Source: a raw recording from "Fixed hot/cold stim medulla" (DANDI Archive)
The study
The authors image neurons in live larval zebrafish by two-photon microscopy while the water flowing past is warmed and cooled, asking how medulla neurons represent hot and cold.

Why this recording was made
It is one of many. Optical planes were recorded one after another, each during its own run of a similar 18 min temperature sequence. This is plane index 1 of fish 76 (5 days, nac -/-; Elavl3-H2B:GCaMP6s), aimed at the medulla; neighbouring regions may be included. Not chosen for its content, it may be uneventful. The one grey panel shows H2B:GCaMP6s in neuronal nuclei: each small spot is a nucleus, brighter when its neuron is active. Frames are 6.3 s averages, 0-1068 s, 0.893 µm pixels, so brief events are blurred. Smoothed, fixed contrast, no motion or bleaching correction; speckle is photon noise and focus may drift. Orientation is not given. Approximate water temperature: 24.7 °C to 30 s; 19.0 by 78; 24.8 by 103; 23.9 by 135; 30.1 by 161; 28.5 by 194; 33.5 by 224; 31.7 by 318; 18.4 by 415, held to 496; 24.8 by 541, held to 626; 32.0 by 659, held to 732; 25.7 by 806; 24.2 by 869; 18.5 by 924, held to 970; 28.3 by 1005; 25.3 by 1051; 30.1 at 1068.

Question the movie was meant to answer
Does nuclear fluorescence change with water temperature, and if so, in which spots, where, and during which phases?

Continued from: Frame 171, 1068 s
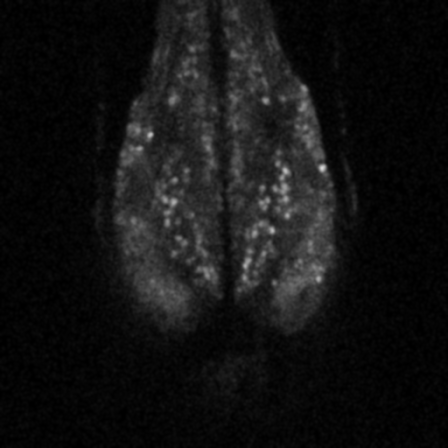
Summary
In other zebrafish work, trigeminal and other somatosensory neurons carry skin temperature to the hindbrain, where neurons transform it into level, change and history signals that can guide swimming. Here, activity alternates between roughly mirror-image groups. During the first cooling, paired paramedian clusters near the wide, rostral end brighten by 44 s and the medial band tips by 63 s; both dim by 94–101 s. Midway groups are bright during heating from 214 to 314 s, then fade by 352 s. The tips lead from 352 s, the clusters follow fully only by about 400 s, and both remain bright through the cold hold to 503 s; the tips then decline over about 100 s. Midway neurons return at 641–697 s and persist until about 760 s, while columns toward the narrow end largely do the reverse. Cooling recruits the tips again by 804 s and, after a lull, by 930–961 s. Each warming also slides the brain several µm toward its narrow end and shifts the imaged depth, most strongly at 1005–1018 s; the shift relaxes during holds.

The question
Partly. Nuclear fluorescence changes repeatedly with water temperature at the level of groups. The best evidence comes from holds, when the tissue has settled to a similar depth. Medial band tips and paired wide-end clusters favour cooling and cold (63, 352–503, 930–961 s): tips are at least six times brighter at 465–496 s than at 250–310 s, and clusters nearly twice as bright. Midway groups favour heat (250–310, 704–732, probably 1068 s), and persistence through the hot holds argues against a pure warming-rate response. Their brightness at 126 s near 24 °C, and again at 1011 s, instead accompanies a depth shift, and the 170 s response is ambiguous for the same reason. Narrow-end columns are dim in both hot holds and active in cold and at 25 °C after cold, but weak near 24.5 °C at 840–867 s. One lateral-margin cluster peaks as cooling from heat begins (182–188, 346, 779, 1030 s). Many single-nucleus assignments remain tentative.

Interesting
1. The medial band tips respond late, about 33 s after fast cooling begins and later still when cooling is slow; near 930 s they build after cooling ends. After the long cold they take over a minute to fade, but only about 25 s after shorter cold. Nuclear GCaMP clears in seconds (about 2 s half-time for a nuclear GCaMP3, PMC4244806), so they may integrate cold and hold lingering excitation. I am moderately confident; saturation hides their peak. Varying cooling rate and duration with volumetric imaging would test this.

2. Clusters and many midway nuclei are active near 21 °C during cooling (396 s) but dim near 21 °C on rewarming (515 s). Slow reporter decay would favour the opposite, so warming may actively inhibit them, although the tissue lies about 4 µm apart at the two times and fish temperature may differ from the estimate. My confidence is low to moderate. Paused ramps at matched temperatures, with a probe beside the fish and blocked inhibition, would test this.

3. Narrow-end columns collapse as midway groups brighten at 641–647 s, before most of the tissue movement, suggesting opponent heat inhibition. A separate run through an adjacent plane of the same fish shows a similar switch. I am moderately confident that heat suppresses the columns, less so of the mechanism: they also declined before warming at 1049 s, and swimming could drive them. Tail recording, silencing midway cells and a calcium-independent nuclear label would separate inhibition, movement and depth.

